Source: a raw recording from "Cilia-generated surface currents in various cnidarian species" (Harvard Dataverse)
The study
The authors film live cnidarians of many groups (corals, anemones, zoanthids, octocorals, hydrozoans, jellyfish and others) after applying fluorescent beads, to trace any water movement along the body surface and study the part cilia may play in it. There are usually three specimens or colonies per species; no treatments or controls are recorded.

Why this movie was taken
It is one of three Fungia specimens in this species survey and was not chosen for what it shows. Fungia is a solitary stony coral: one polyp with radial ridges and a slit mouth (general knowledge; nothing is labelled in the frames). A concentrated suspension of 63-75 µm beads was applied at an unrecorded time. Beads are bright dots or clumps, or discs when out of focus. No tissue stain is recorded, and cilia are not labelled. Single-view colour video under red fluorescence lighting, about 29 µm/pixel (inferred); the round black border is the edge of the optics. The excerpt has 300 frames, 0.1668 s apart, covering 0.0-49.9 s of a 73 s video (one frame in 5 kept, margins cropped). Orientation is unknown. Beads can also move by sinking, leftover flow or animal movement, or stick in mucus; whole-view shifts and focus or brightness changes can come from the camera or operator.

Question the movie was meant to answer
Do beads move over the surface of this coral, and if so where, in which direction and how fast?

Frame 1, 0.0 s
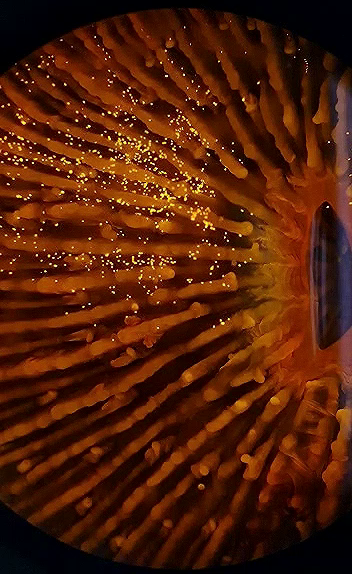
This solitary coral is a single large polyp, its living tissue draped over skeletal septa that radiate from a central mouth. The ridges converge on folded tissue around a dark slit several millimetres long, most likely the mouth, and it may be gaping, although glare over part of it makes the degree of opening uncertain. Small rounded knobs along the ridges are probably short, contracted tentacles.

In mushroom corals generally, the surface epithelium is ciliated and secretes mucus. Beating cilia drive a thin layer of water and mucus that can carry sediment off the polyp, while tentacles, mucus and sometimes ciliary currents bring food to the mouth. Neither cilia nor mucus is labelled here, so the beads test only the transport that would result: whether particles move along septa, across them, toward the mouth or toward the margin.

At the start, the beads occupy one sector of the oral disc between mouth and periphery, on the ridge crests and in the grooves between them, while the opposite sector and the lips are nearly bare. This patch probably reflects where the suspension was applied, perhaps already reshaped by flow. One frame cannot separate beads being carried from beads settling or held in mucus.

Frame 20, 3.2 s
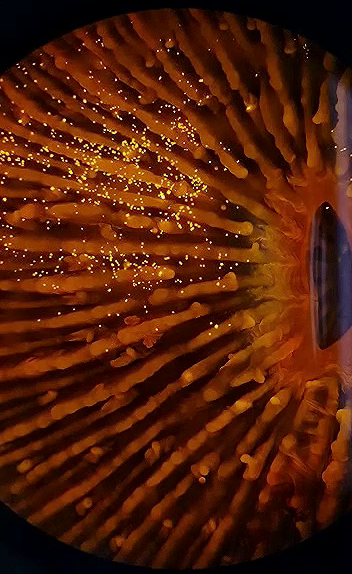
The polyp's surface is already carrying beads outward while the polyp itself stays still. Septa, knobs and mouth keep their positions, so neither animal movement nor a camera shift explains it. Across the loaded sector most beads stream toward the margin along several differently oriented septa, typically at about 0.1 mm/s. Outside the patch, an isolated pair in a groove on its sparse side moves outward by about 0.2 mm, and a neighbouring stray bead and a short string in a distant sector by about 0.4 mm. Nearest the mouth transport is slower: about a quarter of the beads at the inner septal ends barely move and may be held in mucus.

Soft, out-of-focus discs, probably beads higher in the water, behave differently. They glide straight across several septa from the bare side of the disc toward the loaded one at about 0.4 mm/s. Near-surface beads instead fan out along their septa, which fits ciliary transport toward the margin, a cleansing role of coral cilia [PMC7200650], better than one uniform drift. Sinking down a domed disc could still contribute. I see no clear delivery of beads to the mouth.

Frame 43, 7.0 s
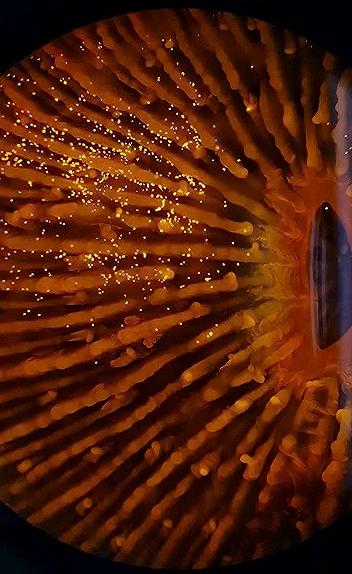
The polyp keeps moving beads toward its margin while its septa, knobs and mouth stay in place. The pair near the inner end of its groove and the stray bead further out both advance outward, by about 0.3 and 0.5 mm. Two beads at the sparse edge of the patch, on more nearly parallel septa, go 0.8-0.9 mm, so speeds are roughly 0.1-0.25 mm/s. Within the patch the dense clumps loosen and beads spread over neighbouring crests and grooves, whereas about a third of those at the inner septal ends barely shift, perhaps held by mucus or lying in slower water.

Several soft, out-of-focus discs, probably beads higher in the water, continue straight across the septa at about 0.4 mm/s, all parallel and all toward the crowded sector. Water above the disc therefore seems to move as one sheet, perhaps as residual flow or the return limb of a circulation driven by the polyp. In the sparse sector the near-surface beads drift partly against that sheet, so it does not readily explain their outward motion. Ciliary transport remains the likelier cause, though sinking downslope is not excluded. I still see no bead clearly entering the mouth.

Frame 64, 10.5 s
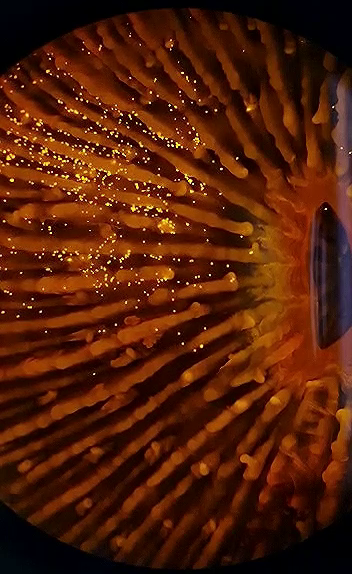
The polyp is still clearing beads outward, but transport now looks less uniform and partly crosses the septa. In the sparse sector, the pair near the inner end of its groove travels on by 0.4-0.5 mm, or about 0.1 mm/s, and a small group gathered in a groove beyond the patch edges toward the margin. The far stray bead, which had been moving obliquely outward, now moves about 0.3 mm mostly across the ridges.

Beside a mid-septal knob, beads first climb out of the groove on the knob's mouthward side and cross the crest to reach the knob's foot, about 0.5 mm. Toward the end of the interval some start back over the crest farther out. Crosswise motion may reflect cilia on the crests working at an angle to those in the grooves, or flow just above the tissue deflected by the knob; sinking alone would not lift beads out of a groove. On one rounded septal end, loose beads draw into a compact clump that then stays put, probably held by mucus. The septa and lips do not visibly move, and I see no bead clearly entering the mouth.

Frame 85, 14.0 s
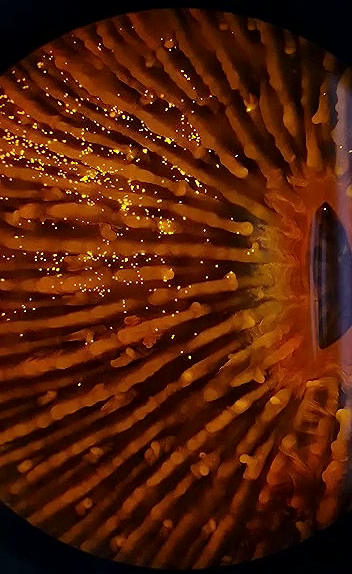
The polyp is still clearing beads outward, and the beads are now being gathered as they move. A loose string of beads beside one septum, just outward of the stationary clump on the rounded septal end, draws into a tight cluster: its leading beads shift 0.4-0.5 mm toward the margin while trailing ones catch up at about 0.2 mm/s. Converging ciliary flow could do this, or mucus binding the beads into a raft; the settled clump nearby shows that some beads do lodge.

The beads that had climbed to the knob's foot now leave it on its outer side and come down over the same crest. They land in the groove they started from, but about 0.7 mm farther out, so the crest and knob send them on an arched detour rather than passing them to a new groove. Sinking could produce the descent alone, but not the climb before it.

In the sparse sector, the inner pair moves about 0.4-0.5 mm outward. The stray bead resumes its outward course, about 0.5 mm, so its cross-ridge motion was a temporary deflection. The septa stay still, and no bead visibly enters the mouth.

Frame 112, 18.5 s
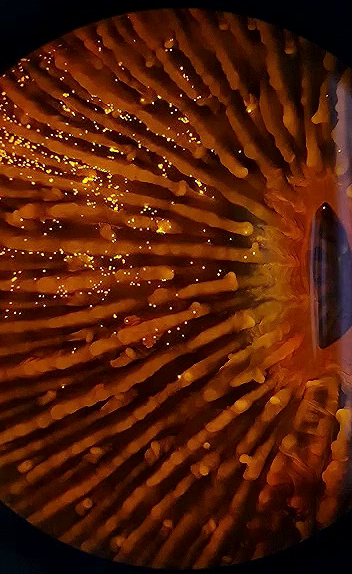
The polyp goes on carrying beads outward, but the bead groups come apart as readily as they form. The tight cluster described earlier loosens as it moves 0.2-0.5 mm toward the margin, roughly 0.1 mm/s. That weakens the idea of a firm mucus raft and suits converging flow, or only weak adhesion, better. The clump on the nearby rounded septal end stays put but thins visibly, and another holds against a crest farther out, so retention is local and leaky.

In the sparse sector the inner pair splits. One bead climbs out of the groove, crosses the adjacent crest obliquely and enters the neighbouring groove, at about 0.1 mm/s with a peak near 0.2 mm/s. The other crosses the same groove the opposite way, meets the far septum beside its rounded bump and is carried outward around it, about 0.6 mm in all. Two beads in one groove thus part in opposite directions, and one of them goes uphill. Sinking should not lift a bead out of a groove, so this favours fine-scale ciliary flow, or residual flow over the ridges, although depth cannot be measured. The outer stray bead advances another 0.5 mm outward. The septa stay still, and no bead visibly enters the mouth.

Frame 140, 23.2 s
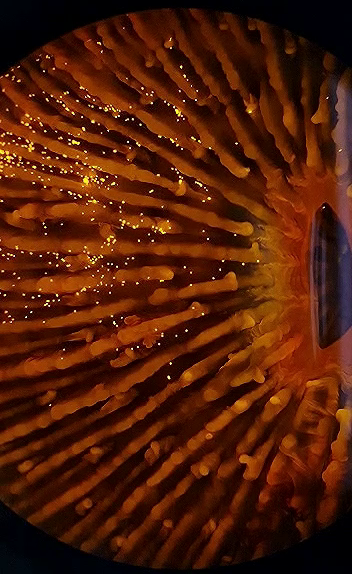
The polyp still moves beads outward, but its ridges now steer some of them across the septa in both directions. Below the mid-septal knob, beads gathered in a groove string out over the crest and collect beside the knob, moving about 0.5 mm at 0.1-0.2 mm/s. They climb on the knob's mouthward side, as others did around 8 s, whereas earlier beads came down on its outer side. Travel both ways over one crest argues against simple sinking and suggests small eddies around the relief, perhaps driven by cilia.

In the sparse sector, the bead that had crossed into the neighbouring groove turns back. It edges outward, recrosses the same crest and by about 22 s is again in its original groove, close to its former partner, having traced an open loop of about half a millimetre. The far stray bead again shifts across the ridges before moving outward, about 0.6 mm in all.

Other beads move outward and gather against a rounded septal end, while the older clump remains, though reduced, so retention continues locally. The septa stay still, and no bead visibly enters the mouth.

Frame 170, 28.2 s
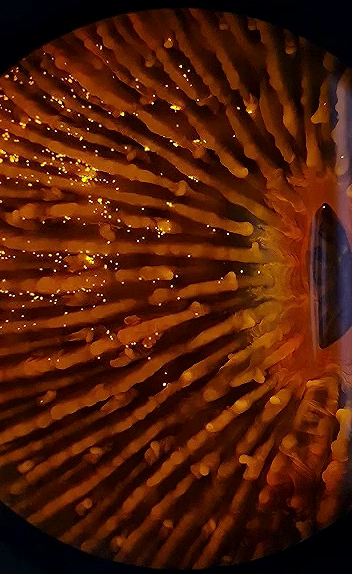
The polyp is still moving beads outward, and its relief repeatedly gathers them into compact groups. The beads strung beside the mid-septal knob now cross back over the crest on the knob's outer side and pack against a lobe in the groove below, about 0.8 mm farther on at roughly 0.2 mm/s. The climb seen at 23.2 s and this descent are two limbs of one arched route: out of the groove on the mouthward side of the knob, past its foot, then back into the same groove nearer the margin. Beads followed the same route between about 8 and 14 s, so a steady local flow, probably ciliary and deflected by the knob, fits better than sinking.

Near the inner septal ends, a scattered string contracts into a small cluster, suggesting converging flow or mucus binding. Older clumps stay lodged. In the sparse sector, the pair draws closer together and advances 0.2-0.3 mm, and the far stray bead about 0.3 mm, slower than earlier. The septa stay still, with no clear delivery to the mouth.

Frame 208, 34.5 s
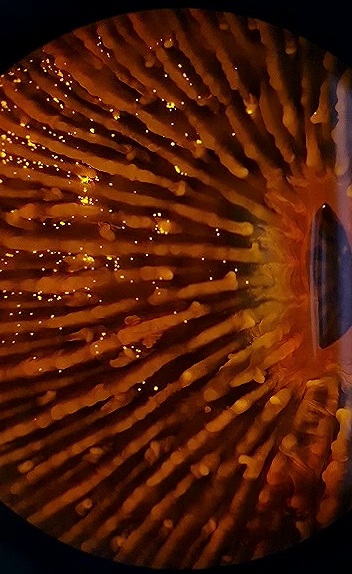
The polyp is still carrying beads toward its margin, but speed varies greatly from place to place. One bright clump runs outward beside a septum for about 1.8 mm. It goes at roughly 0.4 mm/s for the first three seconds and at about half that afterward, while a cluster on a neighbouring septum barely shifts. The small cluster that formed near the inner septal ends advances about 0.5 mm intact, so it was gathered without being anchored, probably by converging flow or a thread of mucus.

Near the mid-septal knob, loose beads straddling one crest draw outward and pack tightly by about 32 s. On the knob's other side, part of the clump packed against the lobe peels off at about 30.5 s. It slides into the channel beside the next septum and runs back toward the mouth for 0.6-0.7 mm at 0.2-0.3 mm/s, then swings across the groove at about 33 s. This countercurrent shows a small eddy in the lee of the lobe, which sinking would not readily produce.

In the sparse sector, a bead crosses in from the neighbouring groove and joins the pair, moving about 0.9 mm, as one of the pair advances about 0.7 mm and the other 0.3 mm. The septa stay still, and no bead visibly enters the mouth.

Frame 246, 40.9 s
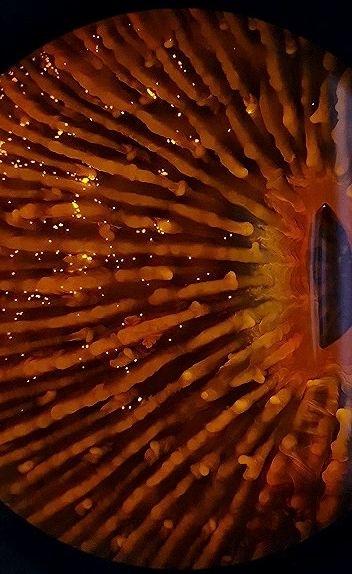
The polyp keeps clearing beads outward, and its clumps prove to be mostly temporary stops. A cluster that had barely moved strings out beside its septum, then repacks about 0.8 mm closer to the margin (about 0.12 mm/s). Loosening and regrouping on the way suits converging ciliary flow with weak mucus adhesion.

The smaller cluster from the inner septal ends also goes outward, by about 0.6 mm until 39.5 s. It then swerves and loosens toward the neighbouring septum, about 0.3 mm in little more than a second, so flow there can turn quickly across the septa. Nearer the margin, one packed clump stretches and creeps obliquely from a groove edge onto a crest, while its neighbour stays lodged. Climbing onto a crest argues against sinking alone, though depth is not measured.

In the sparse sector the pair and the bead that joined it advance as a loose trio, roughly 0.6-0.8 mm each. The septa stay still, and no bead visibly enters the mouth.

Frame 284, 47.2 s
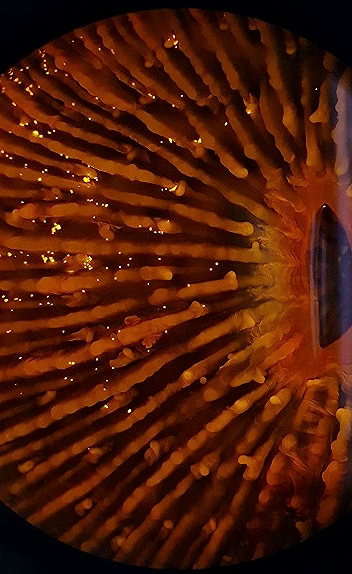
The polyp is still clearing beads outward, and its septa pass them obliquely from groove to groove. The clump that climbed onto a crest in the last interval packs tightly on top by about 44 s, then slides into the next groove while still moving outward, about 0.8 mm in all (0.13 mm/s). Sinking could explain the descent but not the earlier climb, so ciliary flow, or residual flow over the ridges, better explains the whole crossing.

The lodged clump one septum further across sheds beads that run about 1 mm and regroup nearer the margin, joined by beads crossing from the groove beside it. Retention is therefore leaky, probably weak mucus adhesion.

The cluster that swerved at 40 s does not resume its outward course: it drifts about 0.5 mm across the groove and slightly inward, packing against a rounded septal end. Such local reversals suggest small eddies around the relief. The septa stay still, and no bead visibly enters the mouth.

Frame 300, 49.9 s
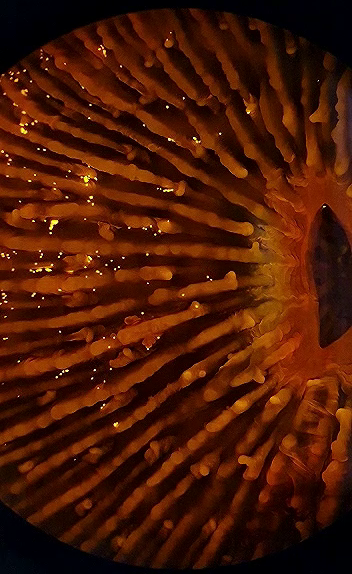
The polyp still carries beads outward, but across the septa as well as along them. One compact group runs along a crest toward the margin, about 0.5 mm at 0.2 mm/s, slowing as it goes. In the crowded sector, a loose cluster crosses its groove and flattens into a row against the next septum, 0.3-0.5 mm away. Ciliary flow meeting the septal wall could produce this lining-up, though residual flow or settling against the wall could too. In the sparse sector, the leading bead or small clump slides outward along the edge of a septum and onto its crest, about 0.6 mm at 0.2 mm/s, while its two companions almost stop beside a small lobe.

The cluster that had packed against a rounded septal end strings out again, its beads reaching about 0.3 mm farther outward, so the reversal at 47 s was a temporary detour. Other clumps stay lodged.

As the glare lifts, the mouth proves to be clearly gaping, about 4 mm long and more than 1 mm wide, resolving my initial doubt; its visible outline shows no obvious opening movement. Still no bead visibly enters, so gaping here is not accompanied by detectable bead feeding.

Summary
This Fungia polyp behaves as a surface-clearing system, with beads travelling outward over septa and grooves that hardly move. At 0.0 s beads crowd the mid-disc and inner septal ends. By 10.5 s the inner part holds about half as many visible beads, by 23.2 s about a third, and by 49.9 s mainly scattered beads and clumps remain. Many probably passed beyond the view, so delivery off the polyp is not shown.

Transport is irregular. Throughout, about four in five moving beads go outward and one in ten inward. Beads repeatedly climb out of a groove mouthward of one mid-septal knob and drop back into it farther out (8-14 and 18-28 s), and beads leaving a clump behind a lobe run briefly toward the mouth at 30-33 s. One clump on a rounded septal end, densest at about 10 s, thins from 18 s and is largely dispersed by 49.9 s, while another farther out persists. Ciliary currents with weak mucus adhesion are the likeliest cause, consistent with the cleaning role of coral cilia and their near-surface vortices [PMC7200650], but neither was visualised. The mouth gapes without obvious movement.

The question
Yes, beads move over this coral, mainly from the inner disc toward the margin, along grooves and crests and obliquely across septa. Moving beads typically go about 0.1 mm/s (usual range 0.05-0.25), slower near the mouth, with brief runs near 0.4 mm/s. A sparse-sector bead followed throughout ends 4.3 mm from its start, averaging 0.09 mm/s. I saw no bead clearly enter the mouth, though glare hid part of it. The other two specimens also show mainly outward movement (about three quarters of moving beads; one checked only for 15 s).

The movie answers where, which way and roughly how fast clearly for the loaded sector, but not for surface transport in the almost bead-free opposite sector. It answers the role of cilia only partly. Out-of-focus beads, probably higher in the water, glide in parallel from the bare sector toward the loaded one, several at about 0.4 mm/s until about 28 s and one steadily at about 0.07 mm/s throughout. Sparse-sector surface beads move partly against this, so a single overlying drift does not explain outward transport, and climbs onto crests argue against sinking alone. Depth is unmeasured and cilia were not stopped.

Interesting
First, water above the disc and beads at its surface move differently. The overlying sheet may be residual flow, or the return limb of a circulation the polyp drives. The difference is fairly certain, the cause uncertain. Rotating the coral, or tracking beads at several heights with cilia reversibly stopped, would separate these.

Second, knobs and lobes create repeated detours, small countercurrents and clumps that later loosen or move on. Weak mucus adhesion plus converging flow could concentrate particles before removal. I am confident of the routes and regrouping, less so of mucus. Mucus staining, mucolytic treatment and less sticky beads would test it.

Third, the mouth gapes, yet beads go outward. The polyp may be rejecting inedible particles (stomodeal distention is listed among coral sediment-rejection behaviours [PMC8795188]), or gaping may serve water exchange or reflect handling stress. Gaping is clear, its meaning speculative. Offering food extract or food-coated beads, with plain beads as controls, would show whether transport reverses toward the mouth.

